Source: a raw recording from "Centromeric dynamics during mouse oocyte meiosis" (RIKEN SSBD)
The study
Confocal time-lapses of mouse oocytes in meiosis, concerned with SUMO, PIAS ligases, Sgo2 and PP2A at centromeres, and with centromeric cohesion.

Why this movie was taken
It is one of several recordings of Sgo2-/- oocytes expressing mNeonGreen-PIAS1-CENP-C, in which CENP-C targets the fusion, carrying the SUMO ligase PIAS1, to kinetochores. Sgo2+/+ oocytes with mNeonGreen-CENP-C were also filmed, probably for comparison. Left: fluorescence, maximum projection of 21 planes 1.2 µm apart; green is the fusion, magenta is not named for this set but is probably H2B-mCherry (chromosomes). Right: transmitted light, middle plane only. 0.068 µm per pixel, 30 µm field; 398 frames about 1.81 min apart, 0 to 717.2 min. The stage at the first frame is not recorded, and no treatment during filming is stated. Projection hides depth, so objects can overlap. Images are smoothed, gamma 0.8, with fixed contrast per channel; bleaching is uncorrected. Whole-field jumps are probably microscope re-centring. Three frames are missing and black.

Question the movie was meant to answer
Probably, how do kinetochores and chromosomes behave over time in an Sgo2-/- oocyte when PIAS1 is targeted to kinetochores?

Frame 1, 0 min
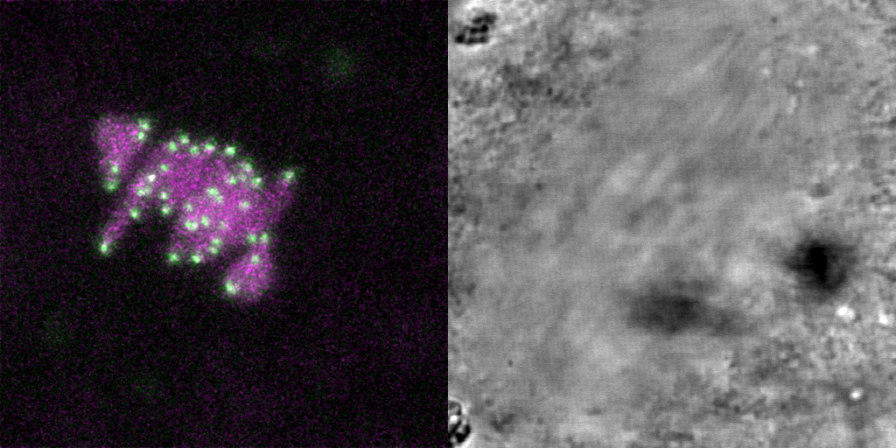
This mouse oocyte is in meiosis, where each pair of homologous chromosomes is joined as a bivalent by crossovers and by cohesion along the sister arms. The two sister kinetochores of each homolog normally act as one, so the 20 bivalents are pulled from two sides. At anaphase I, separase cuts arm cohesin (Rec8) and homologs part, while Sgo2 recruits PP2A to keep centromeric Rec8 uncleaved and sisters paired until meiosis II. This oocyte lacks Sgo2, so that protection should fail, and the CENP-C fusion places the SUMO ligase PIAS1 at kinetochores. The movie can show how chromosomes congress, separate and hold together under both conditions.

The oocyte is most likely in late prometaphase or metaphase I. Roughly 40 fusion foci, some overlapping in projection, sit on a compact chromosome mass, near the number expected for 20 bivalents. Many kinetochores face outward along the two long sides of the mass, and some outlying bivalents carry foci at opposite ends with chromatin stretched or bulging between them, which suggests opposing pull and intact arm cohesion. Faint streaks cross the plate in a granule-poor zone, probably the spindle. The plate is still ragged, so alignment may be incomplete.

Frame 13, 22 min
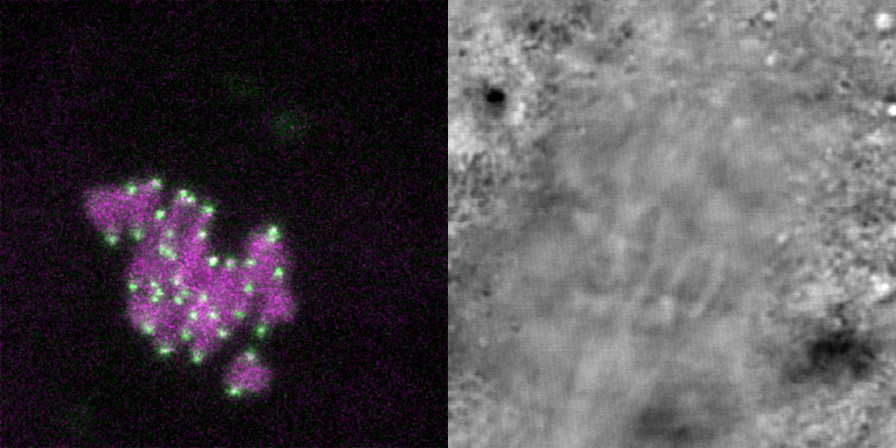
The bivalents keep being pulled and repositioned on the spindle, but homologs have not separated. Over the first 15 minutes several stretch parallel to one another along the spindle axis with kinetochores at their tips, lying in line with the faint streaks in transmitted light. They then crowd into a broader, uneven mass. Its poleward edges stay staggered, with a deep notch on one side at 22 min, so bivalents sit at different positions between the poles. Kinetochore microtubules are probably still adjusting their pull, which favours late prometaphase over a settled metaphase.

One bivalent at the plate edge moves away from the others, is most isolated around 11–18 min, and lies closer again by 22 min. It keeps two foci with chromatin bulging outward between them, as expected if both homologs are attached at the spindle's margin. Arm cohesion therefore appears intact. Loss of Sgo2 has no visible consequence yet, as its protective role is tested when separase acts.

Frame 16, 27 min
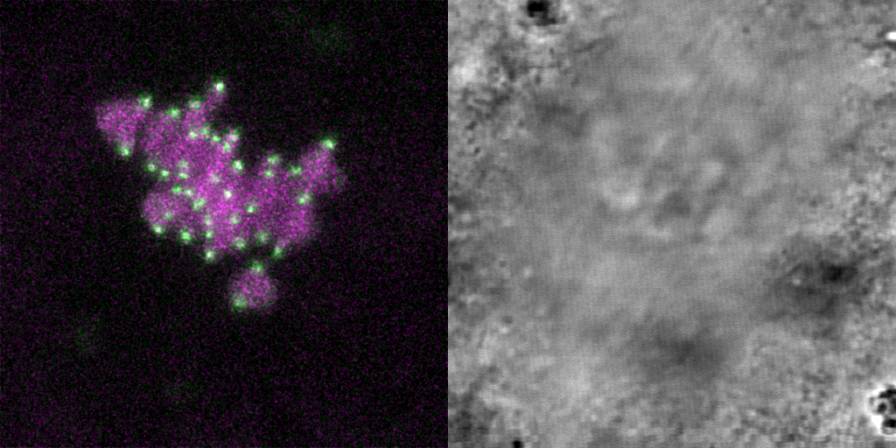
The bivalents keep oscillating under unequal poleward pulls, and the homologs remain joined. From 23 min one kinetochore leads out toward a pole on a narrow neck of chromatin, and it is still ahead of its neighbours at 27 min. Narrowing behind the kinetochore is what tension from attached microtubules would produce. On the opposite face, chromatin with kinetochores at its tip juts out at 23–25 min and is largely drawn back by 27 min, while the notch in the other face becomes shallower and then deeper again. These reversals suggest changing force balance, with no lasting alignment yet.

At the plate's end, two neighbouring bivalents become distinct by 25 min, each with kinetochores at opposite ends, as expected for bi-orientation. The isolated bivalent also keeps its two foci about 2.6 µm apart, so its homologs are not drifting apart. Some foci lie in close pairs, but projection cannot distinguish separated sister kinetochores from overlapping bivalents.

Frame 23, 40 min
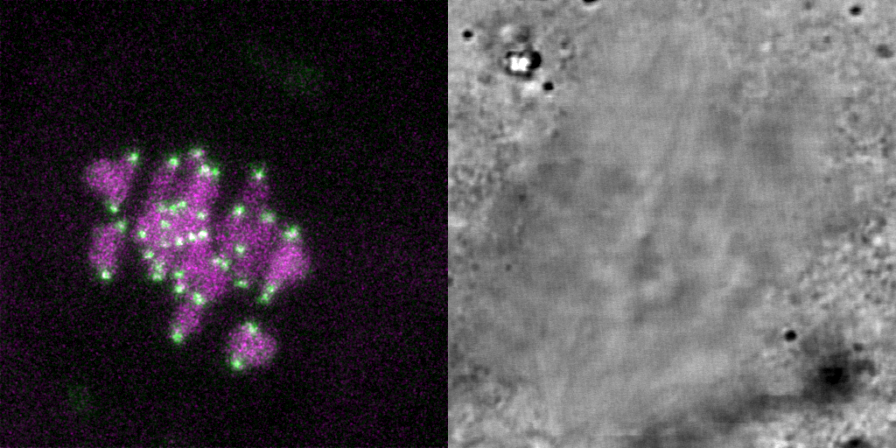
Whole bivalents are now making poleward excursions and coming back, while their homologs stay joined. The narrow neck seen at 27 min proves to be part of a small rod-shaped bivalent: by 29 min a second kinetochore is visible at its trailing end, and at 31 min the rod lies about 3 µm clear of the plate. At 33 min a similar rod is back at the plate's edge, most likely the same one. A rapid return suggests that its trailing kinetochore is attached to the opposite pole, with the force balance reversing. On the other face, a short bivalent with a focus at each end is detached at 38 min and touches the plate again at 40 min.

Between these excursions the bivalents resolve into rods roughly parallel to the spindle streaks, leaving gaps in the plate by 40 min. The marginal bivalent still has its foci about 2.6 µm apart. In other work, Sgo2 recruits the microtubule depolymerase MCAK and limits bivalent stretching; its loss may exaggerate these movements, but this movie alone cannot show that.

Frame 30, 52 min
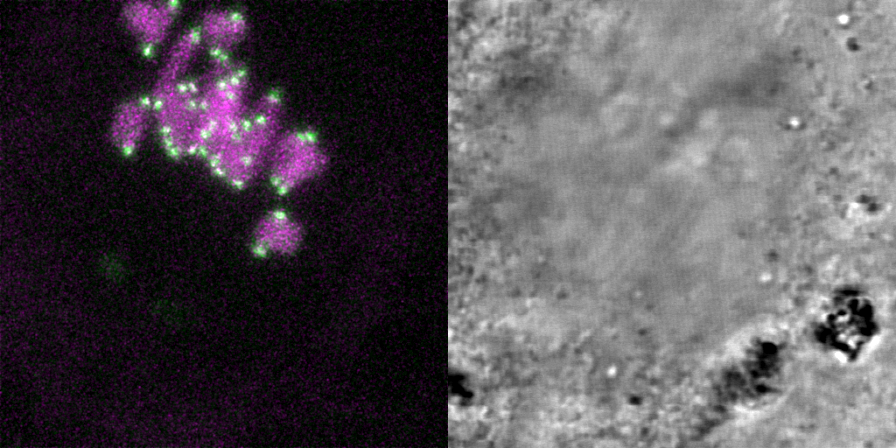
The bivalents are still being pulled by opposing microtubules without settling into a plate, and the homologs remain joined. The rod that stood off one pole-facing side at 42 min, with kinetochores at both ends, touches the mass at 43 min, juts out again at 45–47 min and is partly absorbed by 49 min. It therefore repeats its excursion before the pull on its inner side wins. Meanwhile many bivalents line up as parallel rods, and a cleft splits the plate into two blocks from 42 to 51 min. By 52 min they crowd together again, while a short rod and a bivalent on the opposite face stand apart. The joint drift at 52 min is probably re-centring.

The isolated bivalent touches its neighbours at 43–49 min, then separates again, its foci still about 2.6 µm apart. Arm cohesion therefore appears to hold. At 52 min its neighbour has paired foci at both ends, but two bivalents lay there at 49 min, so overlap explains this at least as well as sister separation. Spindle-attachment turnover probably drives these movements; no anaphase has begun.

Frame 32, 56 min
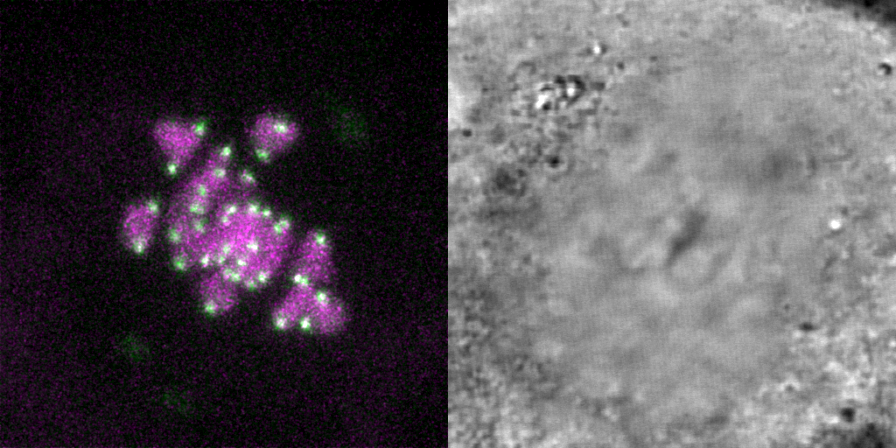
The bivalents keep moving independently along a bipolar spindle, and anaphase has not started. One bivalent that touched the mass at 54 min stands clear on its pole-facing side by 56 min with both foci, about 2.2 µm apart, so it moved whole. On the opposite face a short bivalent juts out, while the central ones crowd into a rounder block with kinetochores along both pole-facing edges.

At the plate's end, the isolated bivalent rejoins its neighbours at 54 min. That cluster had six foci at 52 min and still has about six, but by 56 min one close pair has come apart as its chromatin shifts. This supports overlapping bivalents sliding past one another over separated sisters.

Faint diffuse fusion-channel patches now lie on both sides of the plate, about 20 µm apart across the inferred spindle axis. They shift roughly with the chromosomes during re-centring, so they probably mark the pole regions, though cytoplasmic autofluorescence remains possible.

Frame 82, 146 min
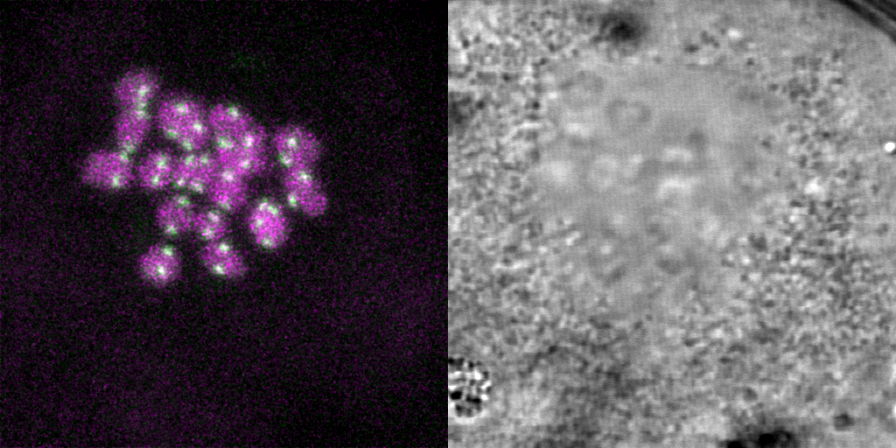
The oocyte is still in meiosis I with its homologs joined, but its whole spindle has probably tilted toward the viewing axis. The bivalents jostle as before until 101 min, lying as rods with a kinetochore at each end. By 146 min they are spread over a broader, looser field, many look rounder, and many paired foci lie nearer 1–1.5 µm apart than the earlier 2–3 µm.

A tilt explains these changes together, because the plate would be seen more face-on and each bivalent foreshortened. The diffuse patches agree: they are about 20 µm apart at 101 min and nearer 17 µm at 116 min, then too faint to place well. Weaker pull on kinetochores could also bring foci closer, but would not by itself spread the bivalents.

The roughly 16–18 resolvable chromatin bodies, some overlapping, fit 20 intact bivalents, so arm cohesion appears to hold and separase has probably not acted. Some earlier raggedness may likewise reflect an oblique view.

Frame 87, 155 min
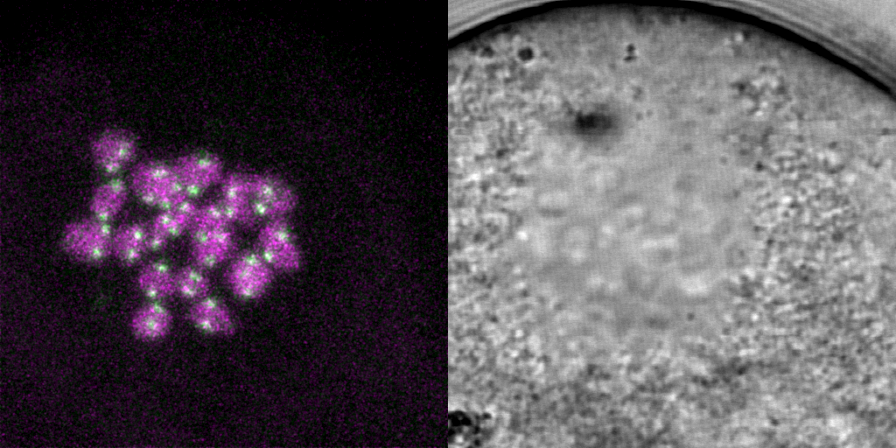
The oocyte remains in meiosis I with its homologs joined, and the bivalents now hold their places across the plate. Nearly every one keeps the same neighbours throughout, unlike the earlier excursions. This calm may be only apparent: if the spindle is tilted toward the viewer, poleward movements run largely in depth and projection hides them.

The spindle probably rocks as well. By 152 min the bivalents open into their clearest array, about 16 bodies, some probably overlapping, with many foci close together. At 154–155 min gaps narrow around the plate's edge and several pairs of foci lie farther apart along a common direction again. Such shared change fits changing tilt better than independent separation, though fluctuating tension could contribute.

The cell edge and chromosomes shift together, so this is re-centring rather than spindle migration toward the cortex. No homologs part into two groups, and single chromatids cannot be identified. Arm cohesion appears intact, and Sgo2's absence remains untested by anaphase.

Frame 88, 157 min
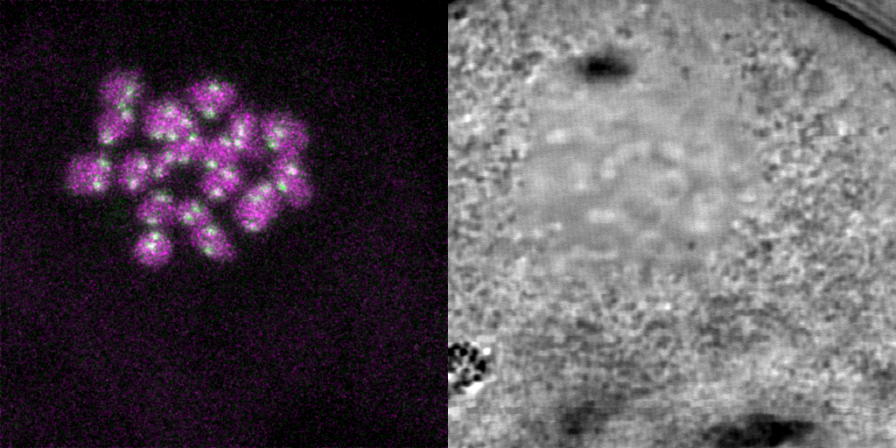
The oocyte remains in meiosis I with its homologs joined, and its spindle has probably rocked back slightly toward the viewing axis. Whole-field movement is re-centring, but after allowing for it the bivalents lie about 1 µm nearer one another along the common direction of their paired foci. Several pairs of foci shorten along that direction, some from about 1.2–1.6 µm to 0.7–1.2 µm. Gaps also open between bivalents that overlapped at 155 min, and one at the plate's edge now stands clear with both foci. Little partner exchange accompanies this, so a changing view explains most of it.

Not every bivalent follows: a large one near the edge elongates as its foci move from about 2.1 to 2.7 µm apart. It may be tilting individually or coming under more tension from opposing microtubules. Its chromatin remains continuous between the foci, as in most resolvable bivalents. Arm cohesion therefore still appears to hold, with no sign of anaphase.

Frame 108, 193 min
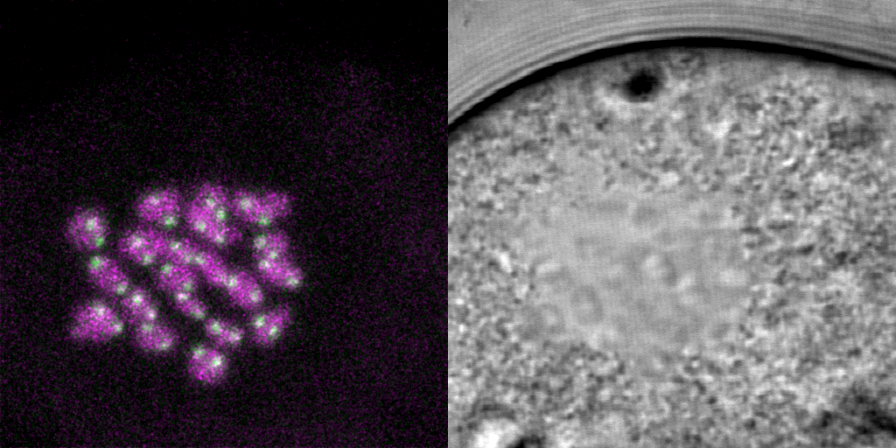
The oocyte is still in meiosis I, and its homologs remain joined while the spindle probably rocks about an axis pointing largely toward the viewer. The bivalents look compact and separately spaced at 163 min. By 170 min many lengthen into rods along one shared diagonal; that direction steepens by 181 min and becomes shallower again by 193 min. The bivalents at the plate's edge keep roughly the same neighbours throughout, including the isolated round one. Small wobbles of a nearly end-on spindle would swing the projected rods this way without rearranging the plate.

One rod at the edge lengthens as its foci go from roughly 1.5 to 2.6 µm apart, but a few rounded bivalents do not lengthen, so individual tension or orientation probably contributes too.

About 18–20 chromatin bodies can now be distinguished, most with two main foci, which strengthens the case for 20 intact bivalents. Arm cohesion appears to hold. The plate's centre stays about 15 µm from the nearest visible cortex, and its closest chromosome about 9 µm, with no clear migration toward it.

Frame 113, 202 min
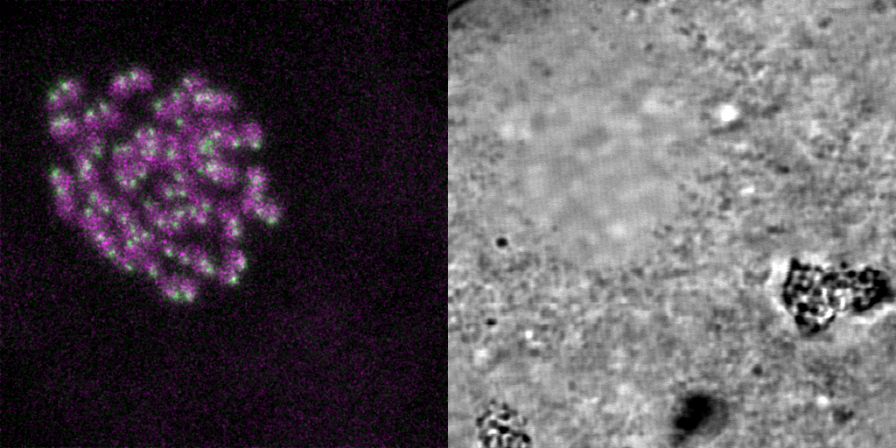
The oocyte has most likely entered anaphase I between 199 and 201 min, with separase cutting arm cohesin so that homologs part. At 195–199 min it still holds discrete bivalents that rock as before. By 201 min nearly all have given way at once to many smaller chromatin bodies, and resolvable foci have risen from about 40 to perhaps 60–80. Such synchrony fits abrupt separase activation. The chromosomes do not form two groups side by side; the nearly end-on spindle inferred earlier would carry homologs apart largely in depth, so both sets overlap in projection. The focal level also changes, which may sharpen some foci but hardly explains the reorganised chromatin.

Many bodies at the edge carry two foci about 0.8–1 µm apart, probably sister kinetochores of one homolog now resolved. Sgo2's absence is now being tested: sisters that remain close may still be linked, or may have lost cohesion without yet drifting apart.

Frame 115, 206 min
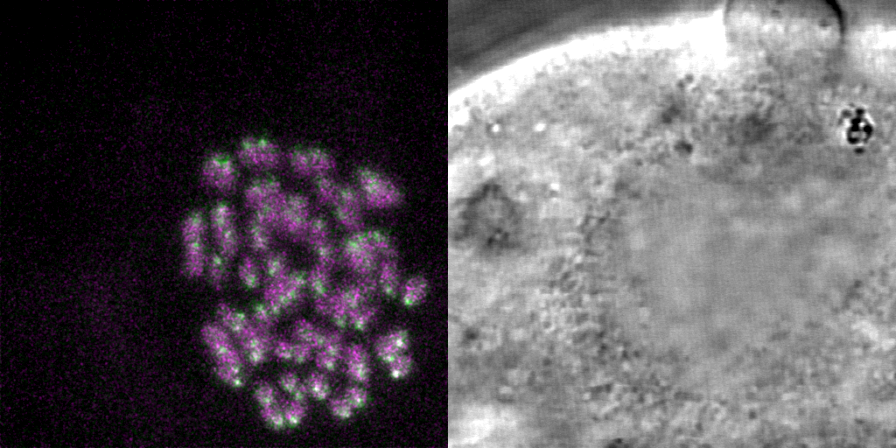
The oocyte probably continues anaphase I, with spindle forces moving the homologs apart mostly in depth but partly across the view. The chromosome array lengthens along one axis from about 16 to 17.5 and then 19.5 µm, while its width stays near 16 µm. At 206 min a cleft reaches partway across it, and several outermost chromosomes at both ends carry their kinetochores on the outer side, as expected if microtubules pull them poleward with arms trailing. No two clean groups have formed, so a rocking spindle, or cell drift during the stack, could contribute to the stretch.

About 30–35 bodies can be distinguished, fitting 40 overlapping homologs better than 20 bivalents. Many at the edge still carry two foci about 1 µm apart, so most resolvable sisters have not dispersed. That does not show protected cohesion: in other work, unprotected sisters can separate together in anaphase I and scatter only in meiosis II.

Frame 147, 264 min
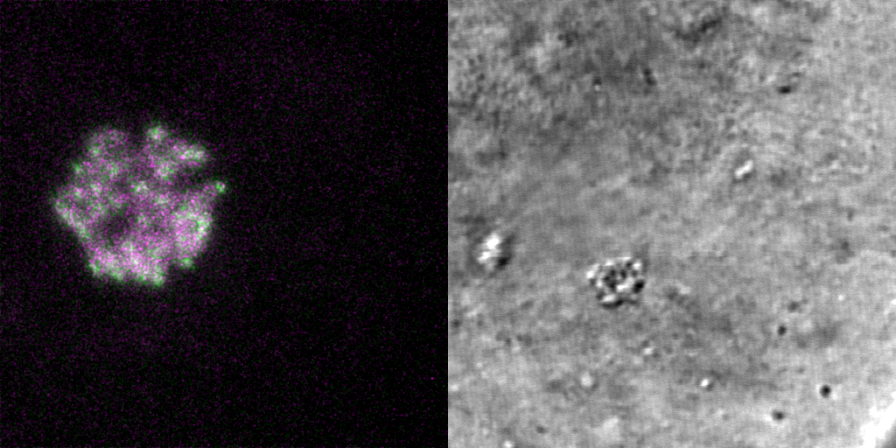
The oocyte completes homolog separation, and one chromosome set gathers in telophase I. By 211 min about eight chromosomes lie beyond the cleft, their centre about 10 µm from that of a 12 µm group. Only about three remain at 213 min and none by 215 min, apart from faint out-of-focus fusion signal. The second set has therefore moved aside and out of the imaged depth, as expected on a spindle tilted toward the viewer; the focal shift probably hastens this. No polar body can be identified.

The fusion also changes place. Its signal along chromatin, relative to histone, has doubled by 213 min from its level at 201 min, and it stays high to 264 min. Chromosomes are still separate when it rises, so crowding is not the main cause. Falling Cdk1 activity probably lets the fusion bind chromosome arms; SUMO itself is not reported here.

After 226 min the chromosomes crowd into an 11–12 µm rosette with many kinetochores at its rim. No chromatids scatter, so sisters may remain linked or merely be held together by crowding.

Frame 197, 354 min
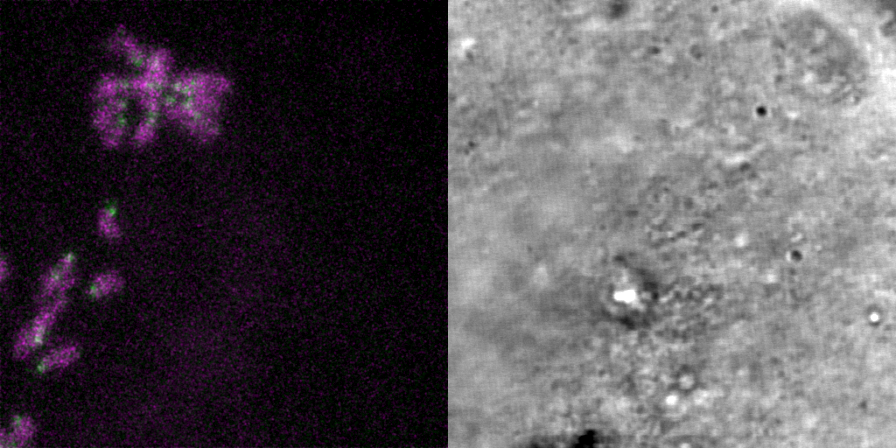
The crowded chromosomes come apart, probably because sisters without Sgo2-protected cohesin cannot hold together once microtubules pull on them. They stay packed through 278 min, open into a wider array by 294 min and are scattered by 309 min. As they loosen, the fusion leaves the chromosome arms: its signal there, relative to histone, nearly halves between 273 and 293 min. Both changes fit exit from telophase and return to M phase for meiosis II.

At 323 min the chromosomes string out over at least 25 µm, and by 327 min roughly 25–30 bodies can be resolved. That exceeds the 20 dyads of one homolog set, so at least some sisters have probably separated. Several short rods carry one clear focus at one end, as single telocentric chromatids would.

From 316 to 323 min a large, bright chromatin mass without kinetochore foci lies beside a line that may be the cell boundary. It is probably the first polar body's chromatin, though only its edge is seen.

At 354 min one cluster, about 9 µm across, has foci inside and chromatin outward, as if gathered around a pole, while other rods lie up to 20 µm away.

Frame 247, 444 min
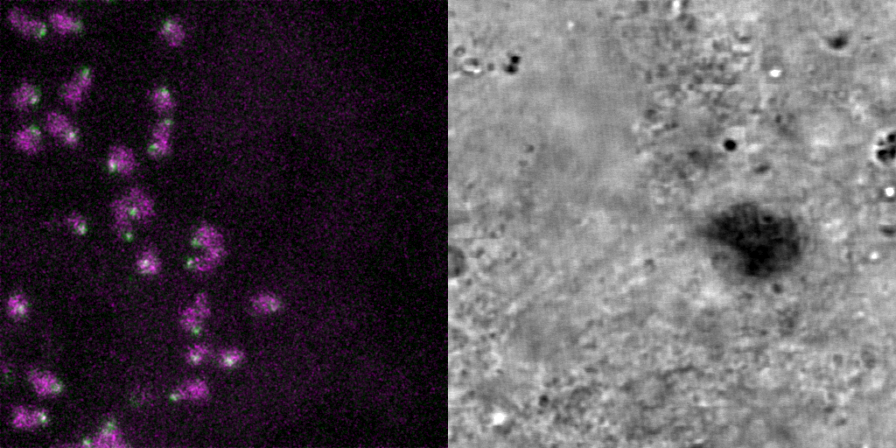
The oocyte's chromosomes now disperse further, as expected if most are single chromatids, which lack a sister to bi-orient against and so balance poorly on a spindle. The pole-like cluster seen at 354 min stays recognisable until about 392 min, with rods strung along a shared diagonal beside it at 369–385 min. It then loosens into separate bodies while slipping partly out of view. Small clusters and strings left at 414–430 min have largely given way by 444 min to about 25 bodies spread over nearly 30 µm.

Many carry one focus, or one tight pair, at one tip. That matches a single telocentric chromatid and strengthens the case that sister cohesion has been lost. A few larger bodies may be sister pairs or overlaps. Kinetochores now point in mixed directions, without a common pole. The bodies also look shorter and rounder than at 354 min, perhaps through compaction, weaker pull or end-on viewing.

No nuclei reform and no two sets segregate, which fits a continuing M-phase state, probably a meiosis II-like arrest, though re-centring can change which chromosomes are in view.

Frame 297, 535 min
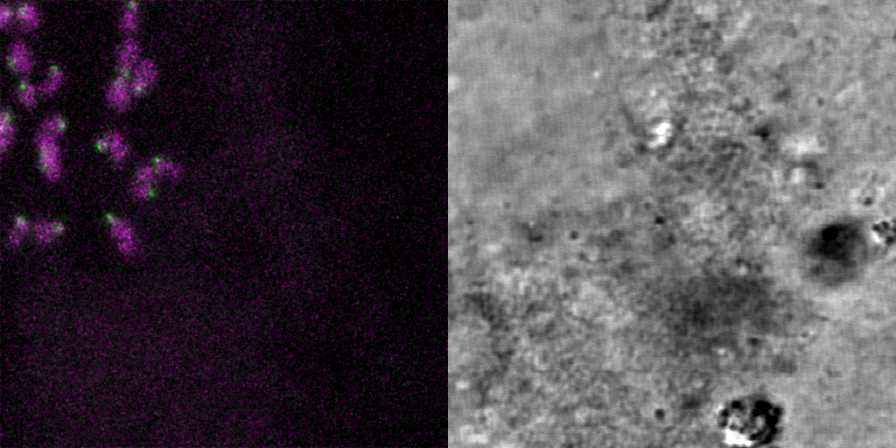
The oocyte still appears held in M phase, with chromosomes condensed and scattered. From 444 to 535 min no nuclei reform and no two sets segregate, which fits a prolonged meiosis II-like arrest but does not prove that stage.

Small groups form and change: compact bodies at 459–475 min give way to looser clusters by 504 min. At 535 min several chromosomes lie end to end, and others look rod-like again, up to about 4 µm long. One isolated rod carries its kinetochore at one tip, again matching a single chromatid, so the rounder shapes at 444 min were probably partly end-on views. Some pull from microtubules could also orient these rods, but no plate or common pole forms.

Fewer chromosomes are visible, about 15 at 535 min, because the array lies partly outside the view. Between 504 and 520 min it shifts about 5 µm together with a granular cytoplasmic aggregate, so that move is field or cell drift. The aggregates, about 4–5 µm across, are probably clustered vesicles or other organelles passing through focus.

